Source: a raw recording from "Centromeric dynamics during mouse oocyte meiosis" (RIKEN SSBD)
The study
The collection follows SUMO, PIAS ligases, Sgo2 and PP2A at centromeres, and centromeric cohesion, in mouse oocytes in meiosis.

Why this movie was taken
It is one of several recordings of oocytes expressing dominant-negative PIAS tethered to kinetochores, through a Rec8 fragment that by its name is either cleavable (Rec8f, this movie) or non-cleavable (Rec8f(nc), other movies). Left panel: green is mNeonGreen on the PIAS(dn)-Rec8f-CENP-C fusion, magenta is H2B-mCherry (chromosomes); maximum projection of 10 planes 2.6 µm apart, so depth is lost and signals at different heights can overlap. Right panel: transmitted light, middle plane only. Field 30 µm, 0.119 µm per pixel. 147 frames about 6.02 min apart, 0 to 879 min; the stage at the first frame is not recorded, and no stimulus time is given. Smoothed, gamma 0.8, one fixed contrast per channel, so a weak channel can show mostly background; bleaching is uncorrected. Jumps of the whole field are probably microscope re-centring. One frame is missing and black. The recording was not chosen for what it shows and may be uneventful.

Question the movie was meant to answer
In an oocyte expressing the cleavable fusion, where is the green signal over time, if visible, and how do the chromosomes behave?

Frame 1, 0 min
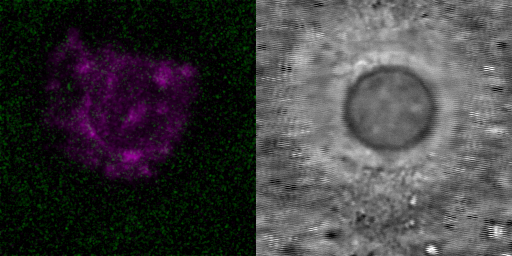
This is a fully grown mouse oocyte still arrested in prophase I, with its nucleus (the germinal vesicle) intact. H2B-mCherry fills a nuclear territory nearly 20 µm across, and chromatin is denser in scattered clumps and in an arc along the edge of the large nucleolus, the smooth, round body about 10 µm wide in transmitted light. The chromosomes have not yet condensed into separate bivalents.

When meiosis resumes, the nuclear envelope breaks down, bivalents condense, and a spindle aligns them. Separase then cleaves Rec8 cohesin along the arms so that homologues part, while Sgo2-PP2A is known to protect centromeric Rec8, keeping sister chromatids together until meiosis II. PIAS ligases promote SUMO attachment. The fusion uses CENP-C to bring dominant-negative PIAS to kinetochores, probably to disturb SUMO-dependent control there. Its Rec8 fragment should let separase release the PIAS part at anaphase I, so loss of kinetochore signal could report cleavage; the non-cleavable version tests what happens if it stays.

The mNeonGreen fusion shows no convincing kinetochore foci: its speckle is as dense outside the nucleus as inside, so it is mostly background. One slightly brighter speck at the nuclear edge is ambiguous. The fusion may be scarce, not yet accumulated, or below detection.

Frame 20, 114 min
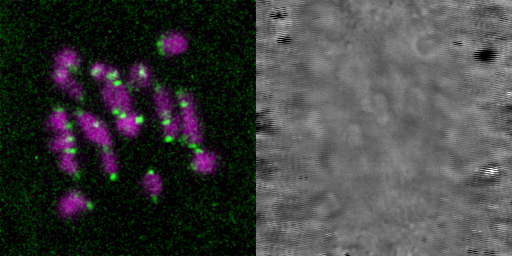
The oocyte has resumed meiosis: between 12 and 18 min the nucleolus disappears and the chromatin gathers into a compact mass, so the germinal vesicle probably broke down in that window. H2B-mCherry then resolves from a clump with protruding arms (36 min) into separate, spreading condensed bodies (78-96 min), presumably bivalents.

The PIAS(dn) fusion is at background level at 18 min but already forms a few foci on chromosomes by 24 min, and these sharpen and brighten until about 66-90 min, as expected for CENP-C targeting to kinetochores. It also coats whole chromosomes diffusely, most strongly around 42 min, and this coat fades as the foci grow. Envelope breakdown may have given cytoplasmic fusion access, or CDK1 activity may have strengthened CENP-C binding; continuing synthesis could also contribute.

By 114 min several bivalents are elongated and roughly parallel, with foci toward opposite ends. Microtubules from an increasingly bipolar spindle are probably pulling homologous kinetochores apart, although the spindle is unlabelled. Other bivalents lie apart and no compact plate has formed, so this is prometaphase I. The persisting foci fit a fusion not yet cleaved, before anaphase.

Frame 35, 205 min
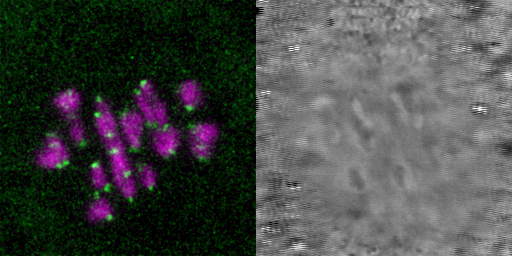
The oocyte is still in prometaphase I: bivalents keep changing places without settling into a plate. They briefly form an arch (132 min), spread along the probable spindle axis (157-175 min), surround an open centre (193 min) and regroup into a loose band by 205 min. Their spread along that axis fluctuates, so the final narrowing is not yet firm congression. Unstable kinetochore-microtubule attachments and chromosome-arm forces probably drive this movement. In other mouse oocytes, prometaphase bivalents form a belt around the young spindle, which could explain the open centre.

Several bivalents keep similar long-axis orientations with PIAS(dn) foci at opposite ends, supporting bipolar pulling on linked homologues. The long chromatin column at 205 min, with foci mid-length as well as at its ends, is probably two bivalents overlapping end to end, not homologues separating.

The fusion stays at kinetochores, so nothing suggests cleavage. Its foci look somewhat weaker by 175-205 min, but bleaching or focus could explain that. Whether the fusion slows alignment needs a control.

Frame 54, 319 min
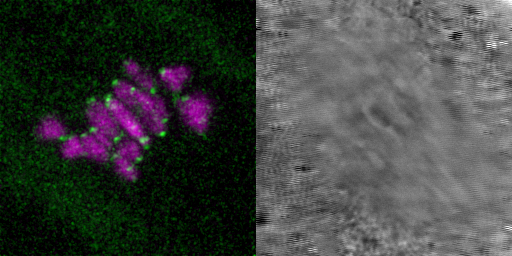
The oocyte is bringing its bivalents toward a metaphase I plate, but alignment is incomplete. The lone bivalent still lying poleward of the group at 241 min has joined it by 265 min, and by 319 min the central bivalents lie side by side, long axes parallel, with PIAS(dn) foci at opposite ends. This fits more stable bipolar attachment, with opposing pulls and arm forces balancing near the spindle equator. Bivalents at both flanks remain outside the row, including one apart since 241 min.

The shared bivalent axis has turned by roughly 30°, probably because the spindle rotated. Faint diffuse fusion signal or autofluorescence now appears on both sides of a darker zone running along that axis, as if the unlabelled spindle excludes it.

Homologues remain linked and foci stay at kinetochores, but their contrast keeps falling, by roughly a quarter since about 200 min, while H2B-mCherry brightness holds steady. Focus loss would dim both, so bleaching or slow exchange of the fusion at CENP-C sites is likelier. Oocytes with the non-cleavable fusion dim similarly at this stage, so this slow loss does not report cleavage. Nothing indicates separase activation, as expected while the spindle checkpoint probably still restrains APC/C.

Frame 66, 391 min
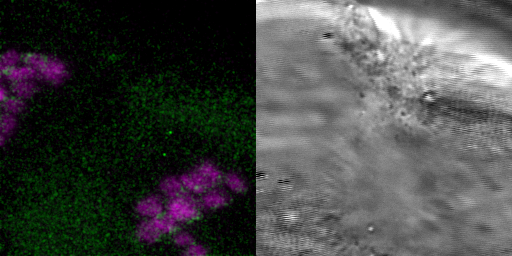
The oocyte has entered anaphase I: between 385 and 391 min the loose metaphase group split into two chromosome sets, their visible centres now about 23 µm apart. Until 379 min bivalents still shuffled without a compact plate, and at 385 min they were still linked, with PIAS(dn) foci at their outer ends and the group slightly longer along the spindle axis. APC/C probably then activated separase, which cleaved arm Rec8 so spindle pulling and elongation could part the homologues. No chromatin lags between the sets, but one is partly outside the field, so equal segregation is unproven.

The fusion's kinetochore foci lose more than half their contrast in this one interval, leaving a few dim ones. H2B-mCherry dims far less, so kinetochores leaving the imaged depth cannot explain most of it. Loss coinciding with separation fits separase cutting the Rec8 fragment and releasing mNeonGreen-PIAS(dn). Oocytes with the non-cleavable fusion also dim at anaphase, but less, so weaker CENP-C binding as CDK1 activity falls, or another cleavage-independent loss, probably contributes.

The cell surface looks notched beside the midzone, possibly an early polar-body furrow.

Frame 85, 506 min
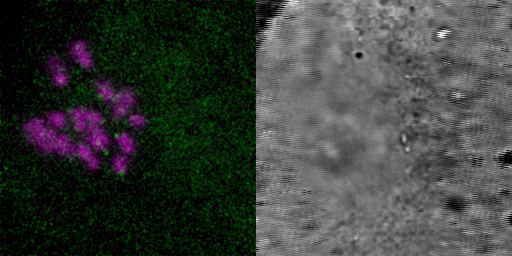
The oocyte leaves anaphase I and goes straight toward meiosis II. The followed chromosome set packs into a dense crescent about 9 by 5 µm by 421-427 min, stays compact at 446 min, loosens by 470 min and scatters over about 20 by 14 µm by 488 min. It forms no smooth interphase-like nucleus. CDK1 activity probably rises again as a second spindle assembles, making this early prometaphase II. Broad surrounding cytoplasm suggests this is the oocyte's set; the partner lies outside the field, so polar-body extrusion is unconfirmed.

At 506 min the chromosomes remain unaligned. Several are two-lobed, as expected for sisters still joined by protected centromeric Rec8, but overlap prevents reliable counting and some could be single chromatids.

PIAS(dn) fusion foci fall nearly to background at 397 min, then show weakly again on the crescent, many along its convex edge, where kinetochores leading toward the pole would lie. A few weak foci persist on the scattered chromosomes at 500-506 min. The loss at anaphase was therefore incomplete or is being partly refilled; packing of kinetochores into a small crescent may also make residual fusion easier to see.

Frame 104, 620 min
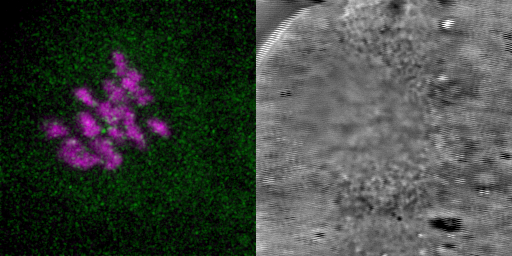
The oocyte remains in prometaphase II, its chromosomes still rearranging rather than forming a metaphase plate. They draw in from the scatter to a rosette about 13 µm across at 524 min, bunch at 542 min, then spread again. At 524 min roughly 18-20 bodies can be separated, close to the 20 dyads expected, which argues against widespread sister separation, although overlap limits the count. By 602-620 min many share a similar long-axis direction, probably because spindle microtubules are beginning to bi-orient sister kinetochores. Chromosomes on both flanks still lie outside the group. They sit within a smoother, granule-poor zone in transmitted light, consistent with an unlabelled spindle excluding organelles.

Weak, sparse PIAS(dn) fusion foci persist at chromosome edges and between neighbours. Newly made fusion could be binding CENP-C sites again as CDK1 activity recovers and separase is inhibited; incompletely cleaved fusion is the alternative. The foci have only about a fifth of their peak contrast in meiosis I.

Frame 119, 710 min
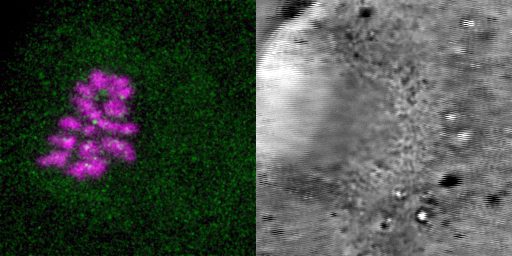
The oocyte is gathering its chromosomes toward a metaphase II plate, though the plate remains loose. Scattered dyads become more parallel by 638 min, and the group narrows along their shared axis from about 11 µm at 650 min to 9 µm at 668-686 min, forming a band about 13 µm long. A lone dyad on the surface-facing side, separate at 650-662 min, joins the band by 674 min, but one lies out on that side again at 680-692 min. By 710 min several dyads point across the band, probably along the spindle axis, as expected when sister kinetochores attach to opposite poles. The narrowing partly reverses by 704-710 min as dyads at one end spread sideways again, so congression is not settled. The opposite end surrounds a small open centre, possibly a tilted part of the plate.

PIAS(dn) fusion foci remain weak but recurrent, some near the middle of elongated dyads. That would fit paired sister centromeres with arms extending outward, but the foci are too faint and overlapping to assign to individual kinetochores. Their persistence alongside chromosomes that have not parted suggests separase remains inhibited. In other unfertilised mouse oocytes, cytostatic factor normally maintains this inhibition at metaphase II.

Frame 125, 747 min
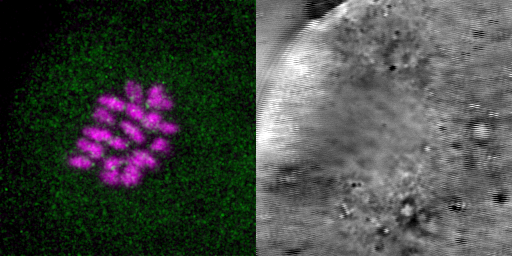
The oocyte is still in prometaphase II: its dyads have lost the narrow band and opened out again, so the plate forming at 680-710 min was not stable. By 722 min they surround an open centre, with several arms pointing outward. The space then fills, and by 741-747 min the dyads form a broad array about 13 µm across. Probably their kinetochore-microtubule attachments keep turning over, although a tilted plate would also look broad in projection.

Many long axes are again parallel, but have turned by roughly 10-15° since 710 min, mostly just after 722 min, suggesting slight spindle rotation. About 17-19 bodies can be separated, which fits about 20 dyads with sisters still joined.

Weak PIAS(dn) fusion foci at 722-735 min lie mostly on the dyads' inward-facing ends. Mouse chromosomes carry centromeres at one end, so microtubules may be drawing centromeres inward while arms are pushed out. The mid-body foci noted at 710 min therefore do not represent all dyads. Nothing indicates anaphase II.

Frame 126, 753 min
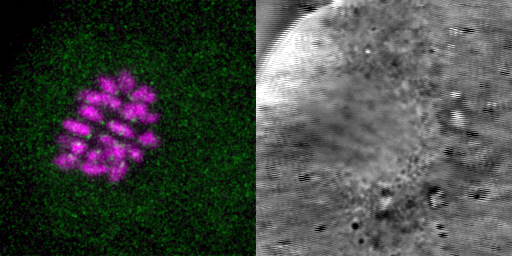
The oocyte is still in prometaphase II. Over these six minutes its dyads reshuffle locally while the array stays about 13 µm across, so there is neither net congression nor separation. The central dyads keep their parallel long axes, probably because spindle forces hold them more steadily. Those at the end farther from the surface notch change places and tilt, and one now lies at an angle to its neighbours, which suggests less settled attachments there.

That loosening lets about 19-20 bodies be distinguished, close to the 20 dyads expected and strengthening the case that sisters remain joined, though overlap still limits the count.

Weak PIAS(dn) fusion foci sit beside the inward ends of two dyads on the surface-facing side, again fitting centromeres drawn inward with arms outward. Other specks barely exceed background. Faint streaks in the granule-poor zone run parallel to the dyads, but could be either chromosomes or spindle fibres.

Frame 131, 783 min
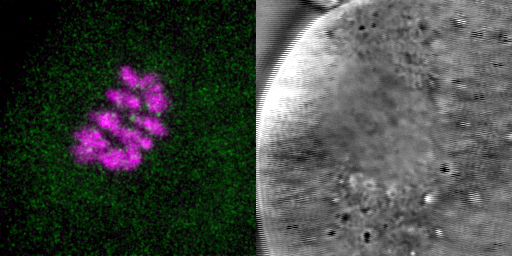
The oocyte is drawing its dyads toward the spindle equator again, but it has not yet formed a compact plate. Measured along the dyads' shared long axis, the array shortens from about 11 µm to 9 µm, mostly between 771 and 777 min, while staying about 13 µm long across it. Kinetochore-microtubule pulling and arm forces are probably rebalancing, though spindle tilt could also change the projected width.

The shared axis swings by about 10° by 759 min, returns by 765 min and then drifts on by a further 10° or so in that direction by 783 min, so the spindle is probably rocking slightly as it turns.

At 759-765 min the dyads lie in two rough files, with weak PIAS(dn) fusion foci mainly at their facing ends. This again fits inward centromeres and outward arms. As the files close up, dyads merge into larger clumps, so the earlier count of about 20 cannot be repeated. A few faint foci remain between them at 783 min. No two sets move apart, so nothing indicates anaphase II.

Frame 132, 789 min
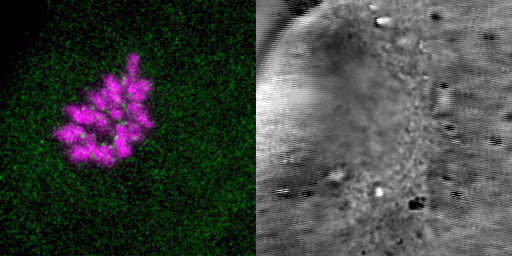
The oocyte remains in prometaphase II: the drawing-in that ended at 783 min has stalled, and the dyads have reshuffled into a looser arrangement. The larger clumps come apart, and at one end dyads ring an open centre about 2-3 µm across, with arms pointing outward. At the opposite end a slender chromosome now extends beyond the group, along the array's length rather than across it. It could be a dyad seen edge-on or one with unsettled attachments; a single chromatid cannot be excluded. Kinetochore-microtubule attachments are probably still turning over, although a small spindle tilt could reopen the centre in projection.

Weak PIAS(dn) fusion foci are somewhat easier to see, mostly beside inward ends around the opening and along the array's midline. This strengthens the case for centromeres held near the equator with arms pushed outward, and for a little fusion still at kinetochores. No two sets separate, so nothing indicates anaphase II.

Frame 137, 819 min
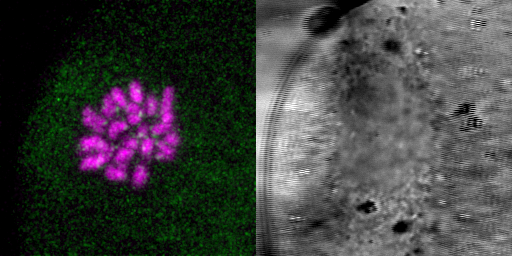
The oocyte's dyads have opened from an elongated array into a rounded rosette about 12 µm across, with most rim dyads pointing radially outward. The change begins by 795 min, when a cleft appears on the cytoplasm-facing side. It closes by 801 min, while the rounded layout persists to 819 min. The spindle has probably tilted, turning its chromosome plate more face-on, though loosening attachments could also spread the dyads. Earlier calls of an unstable plate may therefore partly reflect changing viewing angle; spindle labelling would decide between these.

The slender chromosome noted at 789 min stops projecting beyond the group and becomes part of the rim, so it was not lost from the spindle. Its dimming at 801 and 813 min suggests movement in depth.

PIAS(dn) fusion foci are clearest around the cleft at 795 min and remain weak, mostly interior, as expected for inward centromeres with arms pushed out. About 20 bodies are distinguishable at 819 min, again arguing against widespread sister separation, and nothing indicates anaphase II.

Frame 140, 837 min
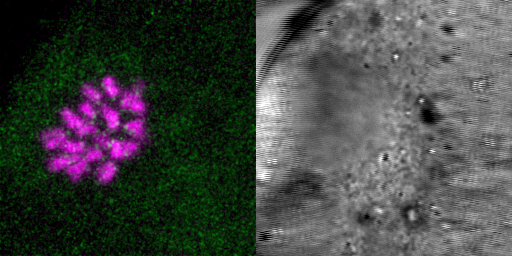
The oocyte is still in meiosis II with its sisters joined, and its dyads are holding their rosette rather than scattering. From 819 to 831 min most rim dyads keep their places and neighbours, pointing outward, while the array stays roughly 12-14 µm across. That persistence favours a mostly aligned plate tilted toward face-on over loosening attachments, so "prometaphase II" may understate alignment; without labelled microtubules or depth information, this stays a guess.

By 837 min dyads at the cytoplasmic end and along one flank crowd into clumps, and several elsewhere lie more parallel. One rim dyad, on the side away from the clumps, dims as if leaving the imaged depth. The spindle is probably tilting again, or dyads are shifting locally. About 20-22 bodies are separable at 825-831 min, fitting 20 dyads with some lobes counted twice, not widespread sister separation.

Weak PIAS(dn) fusion foci remain mostly interior, including one at the inward end of an isolated rim dyad at 825 min, consistent with inward centromeres. Nothing indicates anaphase II.

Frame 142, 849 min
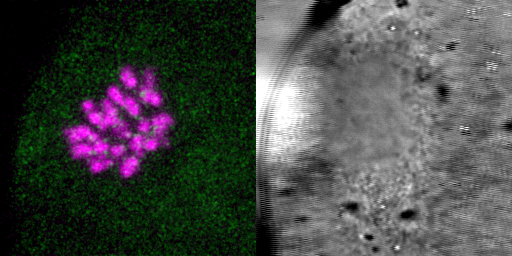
The oocyte is still in meiosis II without separating its sisters, and its dyads are rearranging within an array that stays about 13 µm across. At 843 min the crowded dyads ease apart and several interior ones look short and round, as if seen end-on. By 849 min many on the surface-facing side are elongated and parallel across the array, some nearly end to end. The spindle is probably rocking from a more face-on view toward side-on, though local shifts at kinetochores could do the same.

The dim rim dyad noted at 837 min stays dim but keeps its place beside a brighter neighbour, so it lies deeper or shallower rather than having left the group. About 19-20 bodies are separable at 849 min, again fitting joined sisters.

Weak PIAS(dn) fusion foci are clearer at 843 min, between dyads and at inner ends. One stays on the inward part of that brighter neighbour through 849 min, which favours real kinetochore-bound fusion over noise.

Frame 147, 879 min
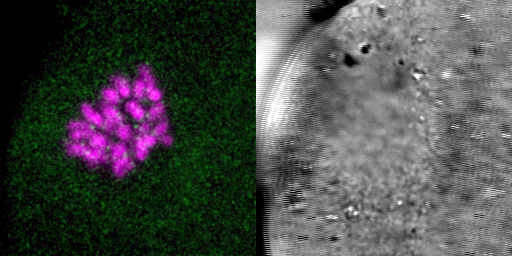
The oocyte ends the recording in meiosis II with no anaphase II visible, nearly 490 min after its chromosomes parted at anaphase I. Its dyads keep reshuffling within an array about 13 µm across, with gaps between the central ones opening and closing, but there is no lasting congression or scattering. This fits sustained separase inhibition, probably cytostatic-factor arrest, though whether the array is a tilted plate or still unaligned remains unresolved.

The dim rim dyad, possibly the slender chromosome first seen projecting at 789 min, juts outward again by 855-873 min but stays beside its brighter neighbour and projects less by 879 min, so its attachment or depth probably varies without its leaving the group. About 20 bodies are separable at 873 min, again arguing against widespread sister separation.

Weak PIAS(dn) fusion foci recur between dyads and at inner ends, clearest at 873 min. Overall, the fusion's foci peak at 66-90 min, fade slowly through meiosis I, drop sharply at anaphase I and recur only weakly. The sharp drop fits separase cleavage, but oocytes with the non-cleavable fusion are no brighter in meiosis II relative to their meiosis I foci, so the late weakness alone is not evidence of cleavage. Any effect of the fusion on alignment still needs controls.

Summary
Meiosis halves the genome in two divisions: separase cuts arm cohesin so homologues part, while protected centromeric cohesin keeps sisters together until meiosis II. At 0 min this oocyte was in prophase I with an intact nucleus. Between 12 and 18 min the nucleolus disappeared and chromatin gathered, so the envelope had probably broken down. Bivalents resolved by 78-96 min. PIAS(dn) fusion foci marked kinetochores from 24 min, peaked at 66-90 min and then faded slowly. Bivalents kept shuffling, came partly into line by 319 min, and split into two sets between 385 and 391 min. The foci lost most of their remaining contrast within about 12 minutes, as expected if separase cut the Rec8 fragment. The followed set compacted (415-458 min), then scattered by 488 min without forming an interphase-like nucleus. About 20 dyads then moved between loose bands and rosettes until 879 min, with weak fusion foci. Sisters did not visibly part, which fits separase held inactive; unfertilised eggs normally do this through cytostatic factor (PMC1794241), and either cyclin B1-CDK1 or securin can restrain separase then (PMC12436617). Polar-body extrusion was not confirmed.

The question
Largely answered for location, partly for cause. The fusion was at background until 18 min, sat at kinetochores from 24 to 385 min, mostly at opposite ends of bivalents, and briefly coated whole chromosomes around 42 min. Its foci fell steeply at anaphase I, nearly to background at 397 min, then recurred at about a fifth of their peak contrast, usually deep inside the meiosis II array, as expected for centromeres held inward. Over the first two anaphase frames foci fell to about 15-40% in this and two other cleavable oocytes, but kept about 50-80% in three non-cleavable ones, which supports cleavage. Yet the non-cleavable fusion also dimmed through meiosis I, and its meiosis II foci were no stronger relative to their peak, so bleaching or altered CENP-C binding also removes signal. Chromosomes condensed, aligned loosely, segregated once and stayed as roughly 20 dyads. By the same count one non-cleavable oocyte showed about 30 separable bodies and another about 22, so tethered PIAS(dn) may sometimes weaken sister cohesion; more oocytes are needed.

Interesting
First, anaphase I began without a compact plate: bivalents still shuffled at 379 min. The five other oocytes examined, with either fusion, were also loosely aligned shortly before anaphase. The checkpoint may have tolerated imperfect alignment, or PIAS(dn) may disturb attachment. Loose alignment is fairly certain, the cause is not. Image Mad2 and cold-stable microtubules in oocytes with active, inactive or no tethered PIAS.

Second, weak fusion foci recurred after anaphase I. New fusion may load while separase is inhibited, or some may escape cleavage. Their recurrence is fairly certain, the source unknown. Photoconvert a tagged fusion before anaphase to separate old from new protein, in cleavable and non-cleavable versions side by side.

Third, the meiosis II array stayed restless for hours, opening and closing as its axis swung by 10-15° at a time. The spindle may rock beneath the cortex, or attachments may stay unstable. The motion is clear, but projection hides its cause. Track labelled microtubules and kinetochores in 3D, with mild actin disruption and untethered controls.

